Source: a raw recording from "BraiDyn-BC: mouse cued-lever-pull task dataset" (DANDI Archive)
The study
25 water-restricted, head-fixed mice learned over 15 sessions to pull a lever with the right forelimb within 1 s of a tone and hold it for water. The collection was made to relate cortex-wide activity to movement and behavioural change during learning.

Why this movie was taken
It is an unselected 59.4 s excerpt of one session from an awake male (VGluT1-Cre::Ai162, 116 days old). Excitatory neurons express GCaMP6s, imaged through the intact skull; it reports population calcium, not single cells. Left panel: blue-excited fluorescence, fixed contrast. Right panel: blue minus violet dF/F against each pixel's 25th percentile in the clip, -3.5% (black) to +19.5% (white); some blood-flow signal remains on vessels. Olfactory bulbs top, visual cortex bottom, left hemisphere left. Nine raw frames are averaged per frame (about 0.3 s), blurring fast events. Scale not recorded. Tones (0.2 s): 3.8, 15.6, 22.3, 29.4, 44.2, 55.1 s; water: 4.1, 15.8, 22.9, 45.0, 55.7 s (none after the 29.4 s tone, pull too short). Lever pulls: 4.0-5.5, 10.7-11.3, 15.8-16.9, 17.5, 22.8-24.4, 30.2-31.2, 35.5, 39.3, 44.9-46.1, 50.5, 55.6-57.1 s. Licking accompanies many pulls.

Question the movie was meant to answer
Does activity across the dorsal cortex change around tones, pulls, licking and water, and if so where and when?

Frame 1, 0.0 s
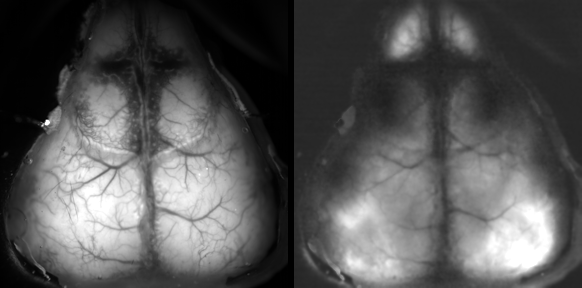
The dorsal cortex of an awake, head-fixed mouse lies beneath intact skull, with the olfactory bulbs in front, frontal and motor areas behind them, then somatosensory cortex and finally visual cortex. Excitatory neurons here carry GCaMP6s, which brightens when calcium enters during spiking and synaptic drive, so each patch reports thousands of cells and their processes together. Surface vessels and the midline sinus absorb light and stay dark. In the task, a tone must be turned into a right forelimb pull, which should draw on auditory input at the lateral edge, left forelimb motor and somatosensory cortex through crossed pathways, and, with licking, orofacial areas in both hemispheres.

Almost four seconds before the first tone, and with no pull under way, the cortex is already active. Calcium is highest, about 14-19% above baseline, in and around the visual areas of both hemispheres, more extensively on the right, while both olfactory bulbs are also raised. Frontal-lateral and left lateral cortex sit near their low baseline, and medial cortex is intermediate. The load sensor reports little body movement in the first two seconds, so this pattern is probably spontaneous, tied to arousal or vision, or left over from something before the excerpt, with sniffing a possible drive for the bulbs. Task responses will therefore arise on top of a changing, uneven background.

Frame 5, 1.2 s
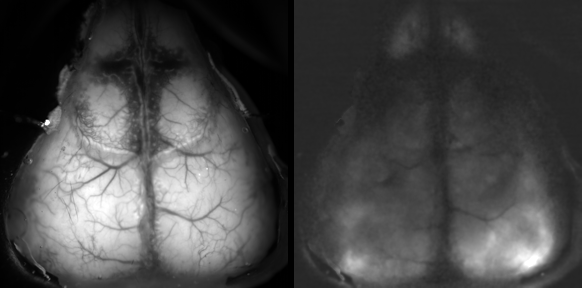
Excitatory drive is withdrawing from most of the dorsal cortex, still well before the first tone and with no pull recorded. Calcium falls steadily over about a second in medial, parietal and somatosensory cortex of both hemispheres, and both olfactory bulbs fall alongside them. That pace suits GCaMP6s, which clears slowly after firing drops, so spiking probably slackened around or before the start of the excerpt.

The decline is uneven. Right visual and posterior-lateral cortex stays clearly raised, with a smaller remnant at the left posterior edge, while the more anterior left posterolateral patch fades more. Those visual areas may still be receiving input, or may simply be decaying from a higher peak. The frontal-lateral and left lateral areas, already low, do not fall comparably, so the regional contrast flattens.

A shared drop across cortex and bulbs suggests an easing of arousal, sniffing or movement, though residual blood-volume signal could contribute.

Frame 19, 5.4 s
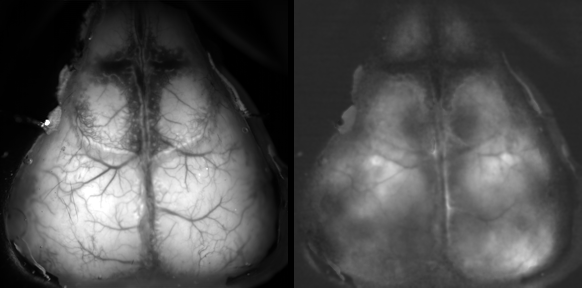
The cortex moves from a quiet state into broad, bilateral engagement around the first rewarded trial, and the change starts before the cue. Calcium keeps draining until about 3.0 s. The right visual patch fades too, so decay from an earlier peak now looks likelier than sustained input, while a right lateral strip persists. Visual and somatosensory cortex then begin to rise at 3.3-3.6 s, ahead of the 3.8 s tone, so this first step is spontaneous or tied to small movements, not evoked by the tone.

The larger rise comes with the pull and the first licks at 4.0 s and now includes frontal cortex. By 4.8 s, after water and with licking in progress, frontal-lateral and central sensorimotor populations are strongly active in both hemispheres, while a medial frontal patch on each side rises only about half as much. By 5.4 s, late in the pull, activity is strongest in somatosensory cortex, probably including limb areas, near 12% on both sides, and right visual cortex has partly recovered. The bulbs rise around pull onset, dip at 4.5-4.8 s during licking and then recover.

Such symmetry exceeds what a right forelimb pull alone should need. Licking is recorded through 5.3 s and body movement is at its highest so far; posture, arousal and reward may add to it, and slow GCaMP6s kinetics blend them. The bright midline sinus is probably blood flow or brain motion.

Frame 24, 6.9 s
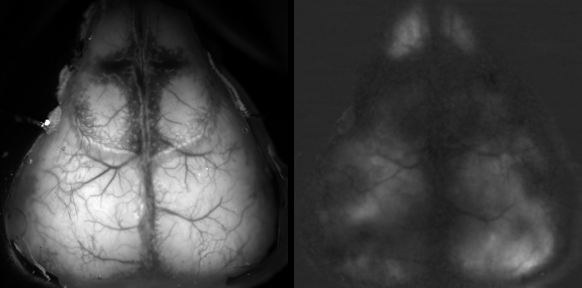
Frontal and sensorimotor populations disengage after the lever pull ends at 5.5 s, and the cortex returns to a posterior-weighted state. Calcium holds near its peak until about 6.0 s, then drains in both hemispheres. Frontal cortex is close to baseline by 6.9 s, while somatosensory cortex, which started higher, keeps a remnant. A decay over about a second fits GCaMP6s clearing after firing drops, though a delayed blood-volume rise could deepen it.

Other circuits do not follow. Right visual and posterior-lateral cortex strengthens until about 6.0-6.3 s and fades only partly, and a left posterolateral patch also outlasts its surroundings. Both olfactory bulbs brighten as the cortex dims, the left more persistently, probably because sniffing drives mitral and tufted cells. Bulb and cortex therefore need not share one arousal signal, as their earlier joint fall had suggested. The pattern resembles that at 0 s, so it may be a recurring state outside pulls.

The midline sinus no longer stands out by about 6.0 s, consistent with blood flow or motion during the movement.

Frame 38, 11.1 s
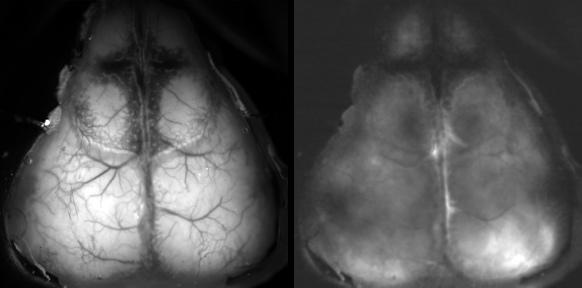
The cortex falls almost silent, then engages broadly during a lever pull that had neither tone nor water. Frontal and sensorimotor cortex reach a low by about 7.5 s, while right visual and posterior-lateral cortex holds its calcium and drops only by 8.4 s; the bulbs are lowest at 9.0 s. Weak, shifting patches in posterior and right lateral cortex follow, including a modest right visual recovery from 9.3 s, probably spontaneous activity.

Both bulbs recover by 10.5 s, just before the pull at 10.7 s and while most of the cortex is still quiet, so sniffing or rising arousal may precede the movement. By 11.1 s, after a brief bout of licking (10.8-11.0 s), both hemispheres are raised, with a medial frontal patch on each side rising less than its surroundings. Cue and reward are therefore unnecessary for widespread engagement; limb movement, licking, posture and arousal are likelier drivers.

Unlike the late first pull, the peak is in right visual cortex rather than somatosensory cortex, perhaps reflecting arousal or visual input. The midline sinus and skull edges brighten too, so brain motion or blood flow may inflate the uniform part of the rise.

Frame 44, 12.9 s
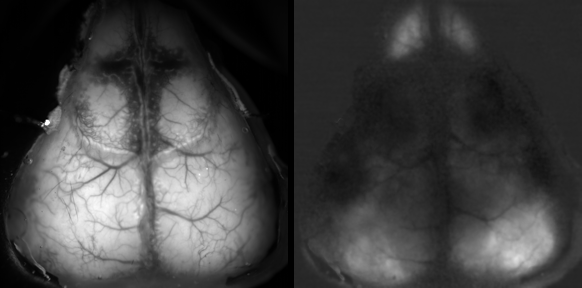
The cortex returns to the posterior-weighted state seen after the first pull, although this pull brought no tone or water. Calcium keeps building briefly after the pull ends at 11.3 s. Right visual and posterior-lateral cortex peaks around 11.4-11.7 s and its left counterpart slightly later, while somatosensory cortex, especially a right lateral patch, is high through 11.7-12.0 s. That patch lies on the same side as the pulling limb, so bilateral posture, facial movement or licking may contribute.

Frontal and lateral sensorimotor populations then drain to baseline or below by 12.9 s, perhaps deepened by delayed blood-volume changes, while visual areas fade more slowly from higher peaks. Both bulbs strengthen until about 12.3-12.6 s as cortex falls, again probably with sniffing.

This repetition supports a movement-linked sequence that does not need reward. The midline sinus signal is gone by 11.7 s while cortex remains bright, so motion or flow at the sinus cannot explain the whole cortical rise.

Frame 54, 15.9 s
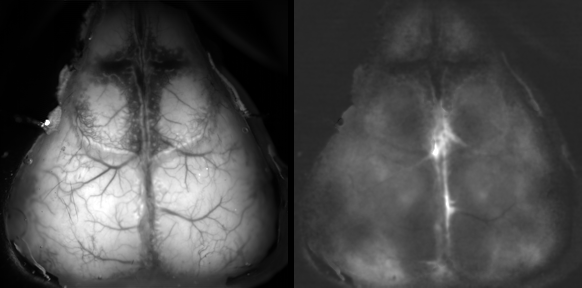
The cortex settles after the unrewarded pull, then starts to re-engage just before the second rewarded trial. Visual areas lose calcium slowly, the right more than the left, until the left posterior edge is about the brightest at 15.0 s. Lateral sensorimotor cortex is darkest near 13.5 s and returns toward baseline by 15.0 s, from delayed blood-volume recovery, renewed firing or both. The bulbs dim, flicker up at 14.4 s and dim again.

A right lateral strip appears by 15.0 s, and lateral and somatosensory cortex on both sides are 2-3% above baseline by 15.3 s. This precedes the 15.6 s tone, as a similar rise did before the first tone, so whisking, posture or rising arousal may be responsible; two trials cannot show anticipation.

By 15.9 s, with pull and licking both starting at 15.8 s, sensorimotor populations are moderately raised bilaterally, medial frontal patches less so, and the bulbs recover. Tone, pull, licking and water fall too close together to separate. The midline sinus brightens strongly only now, along with skull edges, favouring brain motion at pull onset; it cannot explain the earlier lateral rise.

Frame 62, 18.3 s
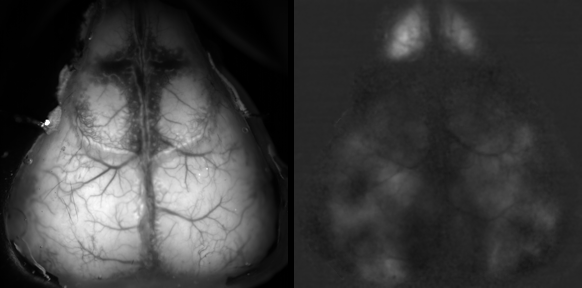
Sensorimotor populations engage through the second rewarded pull, then shut down quickly. Frontal-lateral and somatosensory cortex gain calcium in both hemispheres by 16.2 s. Somatosensory cortex peaks around 16.8-17.1 s, near the pull's end at 16.9 s, with a small hot patch on the right, while medial frontal patches rise only about half as much as frontal-lateral cortex. Both rewarded pulls have now peaked here, whereas the unrewarded one, with only a brief lick bout, peaked in right visual cortex, so licking or drinking may add orofacial drive; three pulls cannot settle this.

The cortex then drains steeply between 17.4 and 18.0 s. The brief pull at 17.5 s evokes no visible sensorimotor re-engagement, so lever movement alone does not reliably recruit broad activity.

The bulbs do the opposite, dipping below baseline at 16.2-16.8 s, during licking, and recovering from about 17.1 s, after licking stops at 16.6 s, to a strong level by 18.0 s. Breathing may change during licking, with sniffing resuming afterwards. This post-pull bulb rise recurs, but strong visual activity does not: only weak posterior-lateral and somatosensory patches remain, so the posterior-weighted aftermath is variable.

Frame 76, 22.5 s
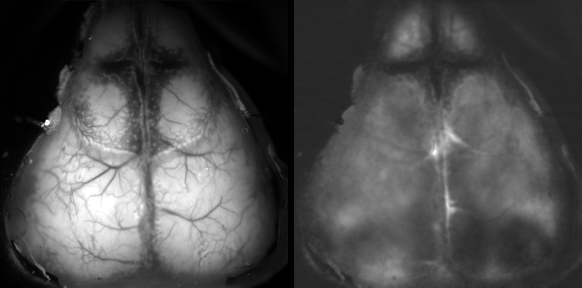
The cortex passes through a quiet period with shifting local activity, then engages widely just after the third tone, as licking starts and before the lever pull registers at 22.8 s. By 18.9 s nearly all of the dorsal cortex is at its low. Right lateral cortex and small frontal patches are raised by 19.8 s, left somatosensory cortex by 21.0 s, and a left posterior visual patch grows until about 21.6 s. With no pull, lick or cue, this is probably spontaneous or tied to whisking or posture. The right lateral strip's return here weakens anticipation as the reason for its appearance before the second tone.

The bulbs dip at 19.5-19.8 s and recover strongly by 21.9 s while cortex remains modest, consistent with sniffing.

By 22.5 s frontal, including medial frontal, and somatosensory populations rise bilaterally, while right posterior visual cortex stays near baseline. Licking has been recorded since 22.4 s, and sinus and skull-edge brightening fits body motion that inflates the rise. Tone, licking and preparation for the pull therefore coincide. Posterolateral bands near auditory cortex are bright, but were already raised before the tone, so an auditory response cannot be isolated.

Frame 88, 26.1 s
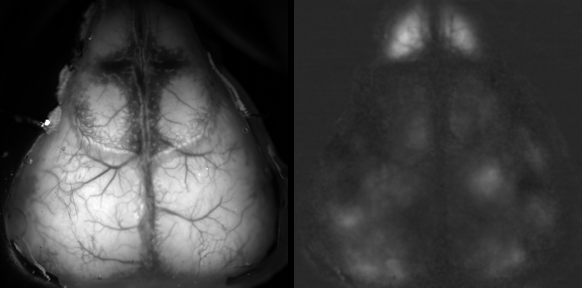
Somatosensory and frontal-lateral populations engage through the third rewarded pull, then disengage as it ends. Frontal-lateral calcium peaks first, at 23.4-23.7 s, and somatosensory cortex of both hemispheres follows at 24.0-24.3 s, slightly higher on the right. Visual cortex stays modest, and medial frontal patches rise clearly but less than their surroundings. All three rewarded pulls have now peaked in somatosensory cortex, strengthening the link with limb use plus licking or drinking, without separating them. The sinus signal lasts until the pull ends and is gone by 24.9 s, while cortex is still raised.

The bulbs behave oppositely: they collapse to baseline by 23.1 s, during licking (22.4-23.8 s), begin recovering by 24.0 s as licking stops but the lever is still held, and are strong by 25.5 s. A switch in breathing with licking could explain this. Brightness need not track sniff rate simply, since faster sniffing tends to depolarise tufted cells and hyperpolarise mitral cells [PMC7378796].

By 26.1 s most cortex is near its low. A compact right somatosensory patch persists, probably through local firing or slower decay from its peak, alongside left posterolateral and posterior visual patches. The left medial frontal patch now slightly exceeds its surroundings.

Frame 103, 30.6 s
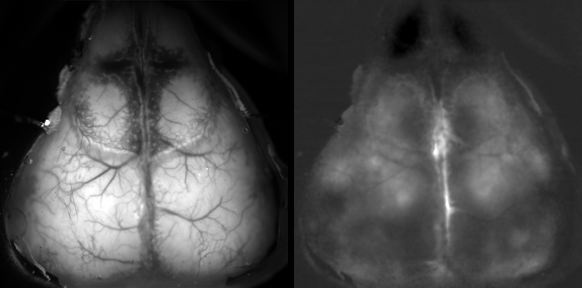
The cortex engages twice in this interval: once briefly without tone, pull, lick or water, then more strongly around the unrewarded fourth tone. After most areas linger near their low, frontal-lateral and somatosensory populations rise bilaterally from 27.9 s and peak at 28.2 s, while right posterior visual cortex stays below baseline. Sinus and skull-edge signals suggest body movement not captured by the lever, and motion probably inflates the rise. Its loss by 29.1 s implies only brief firing.

Sensorimotor populations rise again from 29.7 s, after the 29.4 s tone and with licking that starts at 29.6 s, but before the pull registers at 30.2 s, so cue, licking and preparation remain mixed. By 30.6 s somatosensory cortex is among the brightest cortex, medial frontal patches rise about half as much as frontal-lateral cortex, and visual cortex has recovered modestly. This pattern therefore does not require water, though the mouse licks throughout (29.6-30.8 s), so licking movements remain a candidate.

Both bulbs fade gradually, the left reaching baseline by 29.4 s, then fall below baseline by 30.0 s, the left more deeply. Water cannot be the trigger; altered breathing, the recorded licking or blood-volume changes may be.

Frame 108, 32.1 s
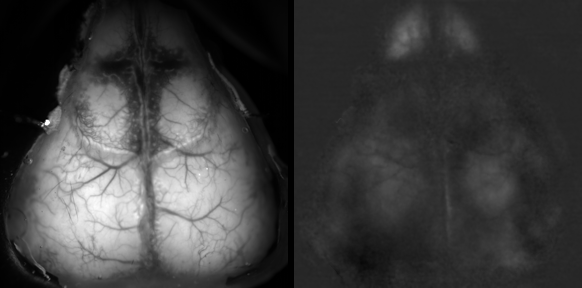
Sensorimotor populations disengage as the unrewarded pull ends at 31.2 s, and the bulbs return as they do so. Frontal-lateral cortex holds its calcium until about 31.2 s, while somatosensory cortex peaks at about 31.2 s, more strongly on the right. Both then drain within less than a second, as after the rewarded pulls, so neither the somatosensory peak nor the shutdown needs water. The sinus signal has largely gone by 31.5 s while somatosensory cortex is still bright, so motion cannot explain that peak.

Somatosensory remnants fade almost in step on the two sides: the right stays slightly ahead at 31.8 s, in proportion to its higher peak, and by 32.1 s the two are nearly equal. Simple decay is therefore enough here, unlike the right-sided patch that lingered after the third pull. Left posterior visual cortex sinks below baseline, perhaps deepened by delayed blood-volume changes.

Both bulbs climb from their trough after licking stops at 30.8 s, pass baseline by 31.5 s and are strong by 32.1 s. The left fell further and now rises higher. This dip and rebound therefore does not require drinking; a breathing or sniffing change around licking or the pull remains plausible.

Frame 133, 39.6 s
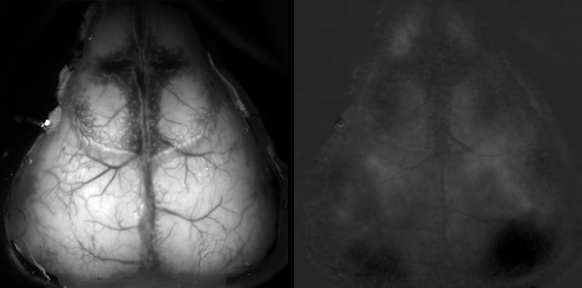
The cortex swings into a strikingly different state: visual areas become strongly active while sensorimotor cortex and both bulbs fall silent, with no tone, lick or water. After the low at 33.3 s, small, roughly mirrored patches appear at 34.5 s, probably coordinated spontaneous activity. The brief 35.5 s pull comes with modest sensorimotor activity, strongest on the right and highest at 35.7 s, so brief pulls vary in what accompanies them.

By 37.2 s the bulbs and lateral sensorimotor cortex are below baseline as a left visual patch emerges. Right visual cortex lights up next, at 37.5-37.8 s, then hollows at its centre into a ring while the left fills and peaks near 8% at 38.4 s; midline cortex is intermediate and sensorimotor cortex deeply dark. Body movement is at its lowest of the excerpt at 36-38 s, which supports stillness, perhaps with reduced sniffing, though visual input or blood-volume change could contribute. In other work arousal also has opposite signs or phases in different sensory areas [PMC5883328]. Bulb dips therefore do not require a lever pull or licking.

The state ends before the 39.3 s pull. By 39.0 s visual cortex has already dropped, the right below baseline, and the bulbs are climbing; sensorimotor cortex follows with the pull and is raised by 39.6 s. This suggests an arousal or state switch that precedes the recorded pull.

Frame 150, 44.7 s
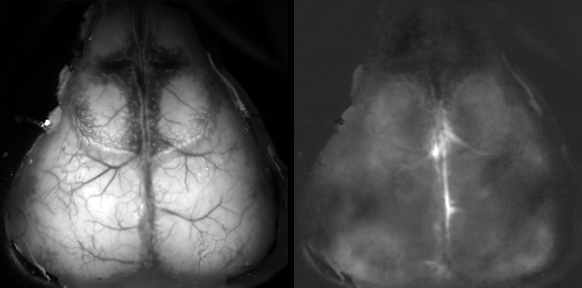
The cortex returns to the quiet-period pattern seen at 38.4 s, with repeated switches between midline, frontal and visual activity, then breaks out of it around the fifth tone. The 39.3 s pull draws only brief sensorimotor activity: by 40.5 s most cortex has dimmed while the bulbs strengthen. Frontal cortex rises briefly at 40.8-41.1 s, but somatosensory cortex is deeply dark on both sides by 41.4 s with the bulbs still bright, so its silencing precedes their collapse.

By 42.0 s the bulbs have fallen and medial posterior cortex, probably retrosplenial and medial visual areas, rises symmetrically, fading after 42.6 s. In other widefield work ongoing activity is most bilateral near the midline [PMC6510533]. Frontal cortex, medial parts included, follows with a brief bilateral rise at 43.2 s. Little body movement at 42-44 s fits stillness, and blood volume may deepen the dark areas.

At 44.1-44.4 s left visual cortex jumps to about 10%, with a weaker ring on the right, while the bulbs and somatosensory cortex are low. The 44.2 s tone falls inside this frame, but the earlier visual burst came without a tone. Licking starts at 44.3 s and the visual signal wanes as frontal-lateral cortex rises bilaterally. At 44.7 s, near the 44.9 s pull, parts of somatosensory cortex lag and the bulbs stay near baseline. The intense sinus signal suggests motion inflates this rise. Water has not yet come, so arousal, cue, licking or early movement is responsible; no distinct auditory patch stands out.

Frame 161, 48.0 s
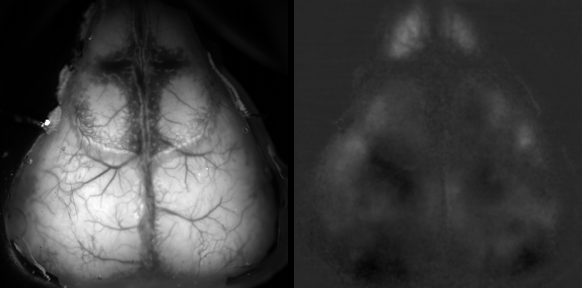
The fourth rewarded pull recruits frontal cortex first and somatosensory cortex later, then both shut down as the pull ends. Frontal-lateral populations, already raised at 44.7 s, peak near 45.3 s, just after water. Somatosensory cortex catches up and peaks at 45.9-46.2 s, about equally in the two hemispheres, with medial frontal patches rising less. This order fits motor drive followed by limb and orofacial feedback, though slow GCaMP6s blurs it. Visual cortex splits: the left falls while the right stays raised until about 46.2 s.

Most sensorimotor calcium drains by 46.8 s, when the somatosensory remnants are about equal on the two sides, so the right-sided remnant seen after the third pull is not a fixed feature. The bulbs are lowest near 45.3 s, recover as licking stops at 45.9 s, before the pull ends, and are strong by 46.8 s.

Lateral strips then brighten again at 47.4-47.7 s, especially on the left, which points to renewed firing rather than residue. At 48.0 s they remain active on both sides while medial somatosensory and posterior visual cortex are dark. With the bulbs bright and the lever released, this may reflect facial movement, whisking and sniffing.

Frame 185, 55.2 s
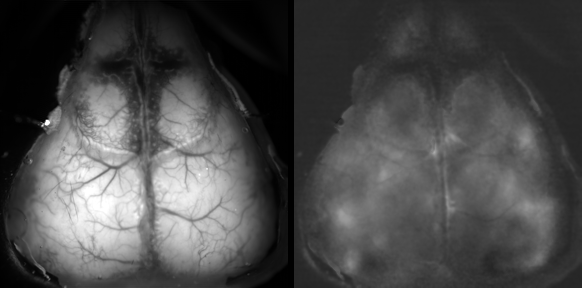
The cortex falls to a low, engages its lateral sensorimotor areas around a brief uncued pull, passes into a visual-dominated state, then rises broadly before the last tone. By 49.2 s the bulbs have collapsed below baseline and medial somatosensory cortex is dark, most deeply on the left. Frontal-lateral bands build from 49.5 s, a second before the 50.5 s pull, and peak at 50.4-50.7 s in both hemispheres, more strongly on the right, while right visual cortex sinks. No licking accompanies this pull, so lateral activity does not need it. The bulbs strengthen until 51.3 s, then fall back with the cortex by 51.9 s; a weaker lateral and bulb rise follows at 52.8-53.1 s.

At 54.0-54.3 s the balance reverses: visual areas are bright bilaterally, first on the right, while the bulbs are low and somatosensory cortex is near baseline. This resembles the 38.4 s state, supporting recurring alternation linked to stillness, sniffing or arousal, though a compact right lateral patch persists.

By 54.6 s, half a second before the 55.1 s tone, calcium rises across frontal, lateral and somatosensory cortex of both hemispheres as visual activity wanes. This step cannot be evoked by the tone; spontaneous activity, arousal or movement is likelier. At 55.2 s, with tone onset and the first licks, the rise continues modestly and the bulbs have partly recovered. The posterolateral patches were bright before the tone, so they are not clearly auditory. Sinus brightening begins to add motion to the signal.

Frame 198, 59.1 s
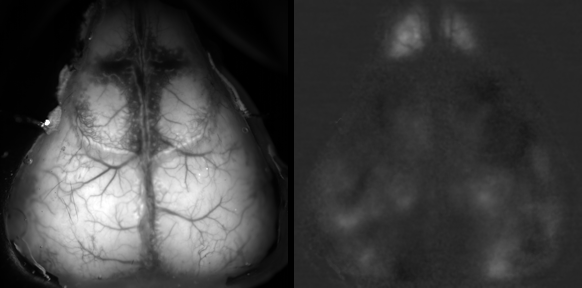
Somatosensory cortex is recruited in both hemispheres through the fifth rewarded pull, then disengages as the bulbs return. Frontal-lateral populations peak first, at 56.1 s, while somatosensory calcium builds to a peak near 57.0 s, at the pull's end, with medial frontal patches rising less. The peak is only slightly stronger on the left (about 15% against 14%). Crossed forelimb feedback would predict a left bias, but earlier pulls were equal or favoured the right, so one small difference is weak support. The peak comes as the sinus signal declines, so motion is unlikely to explain it.

Frontal cortex drains first. By 58.5 s the right somatosensory patch slightly outshines the left despite its lower peak, so decay from a higher peak cannot explain this remnant; continued local firing, perhaps from left limb or trunk posture, is likelier. By 59.1 s only small parietal, left posterolateral and right visual patches remain.

The bulbs plunge at 55.8 s, during licking, start recovering at 56.4 s as licking stops (56.3 s) while the lever is still held, and are strongest near 58.5 s, repeating the probable breathing or sniffing change. Across the excerpt, sustained pulls consistently engage sensorimotor cortex, but tone, licking and water effects remain unseparated.

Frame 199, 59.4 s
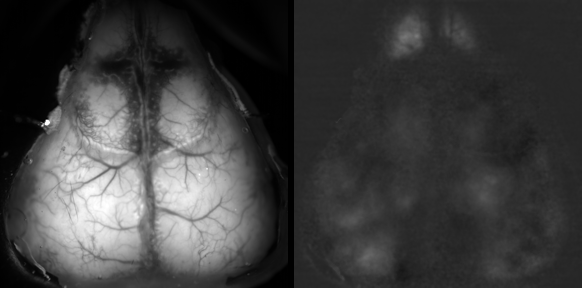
The cortex stays in its quiet, locally patchy post-pull state, but visual activity shifts between hemispheres. The left posterior visual patch, already starting to rise at 59.1 s, gains calcium while its right counterpart keeps fading, so the two visual areas are not sharing one arousal signal here. The left rise probably needs fresh firing, since decaying GCaMP6s cannot brighten, though blood-volume recovery could add a little; spontaneous activity or a visual or eye-movement input are possible sources, neither of them recorded.

The left posterolateral patch weakens. The right somatosensory-parietal patch persists and spreads slightly forward as its centre dims, which fits continued local firing better than decay alone. Right lateral sensorimotor cortex, below baseline after the pull, is drifting back up, through returning activity or blood-volume recovery. Both bulbs remain among the most active regions although they are fading, perhaps with continued sniffing. No tone, pull, lick or water accompanies these changes, so such local shifts are part of the background on which task responses ride.

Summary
Excitatory populations across the dorsal cortex alternated between broad sensorimotor engagement, quiet states with local patches, and visual-dominated states. GCaMP6s calcium reports their pooled activity with a lag. The excerpt opened with strong posterior-lateral activity, especially on the right, and active bulbs (0 s), which faded by about 3 s.

During the five rewarded pulls (from 4.0, 15.8, 22.8, 44.9 and 55.6 s), frontal-lateral and somatosensory cortex rose in both hemispheres, and medial frontal cortex rose less. Somatosensory calcium peaked late in the pull at about 10-16%, usually 0.3-0.9 s after frontal-lateral cortex, then drained within about a second. The unrewarded 30.2 s pull followed the same course, while the uncued 10.7 s pull was broad but peaked in right visual cortex. Brief pulls without licking (17.5, 35.5, 39.3, 50.5 s) drew little or variable activity.

Between trials, visual or medial posterior areas dominated while somatosensory cortex was dark or near baseline (38.4, 42.0, 44.1, 54.0 s). The bulbs often dimmed during licking and pulls and were strong afterwards (26.1 s). Left and right somatosensory peaks differed by less than a fifth, with no consistent left advantage, so crossed forelimb control alone does not explain the engagement; licking, posture and arousal probably contribute.

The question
Partly. Activity clearly changes around sustained pulls: bilateral frontal-lateral and somatosensory cortex rises, the latter peaking near 5.7, 16.8-17.1, 24.0-24.3, 31.2, 45.9-46.2 and 57.0 s, then falls. It follows the load sensor's body movement closely across the excerpt. Water is not required, as the 11.1 and 31.2 s frames show.

Tone responses are not resolved. On three of six trials the cortex was already rising before the tone (3.3, 15.3, 54.6 s). On the other three the broad rise followed the tone but came with licking that began within 0.2 s of it (22.4, 29.6, 44.3 s), before the lever registered. No distinct auditory patch appeared. Licking starts earlier than the pull on several trials but overlaps it on all, so their effects, and any water response, cannot be separated. Similar engagement without any event (28.2 s), motion at the sinus, 0.3 s averaging, slow GCaMP6s, residual blood signal and few trials limit the answer.

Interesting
1. The olfactory bulbs often sink soon after licking starts and recover as it stops, sometimes with the lever still held, even without water (30.0-32.1 s). Breathing or sniffing may change with licking. The pattern is fairly clear here but the cause uncertain: bulbs also dip without licks or pulls (37.2-38.4, 49.2 s), and in two other sessions of this mouse the later rise recurs more clearly than the dip. Nasal airflow recording, with naris occlusion, would test it.

2. Visual or medial posterior cortex becomes active while somatosensory cortex goes quiet (38.4, 42.0, 44.1, 54.0 s), sometimes with little body movement, and at 39.0 s the state ends before the next pull. Visual bursts with quiet somatosensory cortex also occur in other sessions of this mouse. This may be a resting or arousal-linked state. Confidence is moderate for the pattern and low for its meaning; blood volume could deepen the dark areas. Face, pupil and body video, recordings in darkness and full haemodynamic correction would help.

3. A right somatosensory patch, on the pulling limb's side, outlasts two pulls (26.1, 59.1 s), but the two sides fade about equally after two others (32.1, 46.8 s). It may reflect left limb or trunk posture, or chance. Confidence is low. Limb tracking and sensory mapping of the patch would test this.

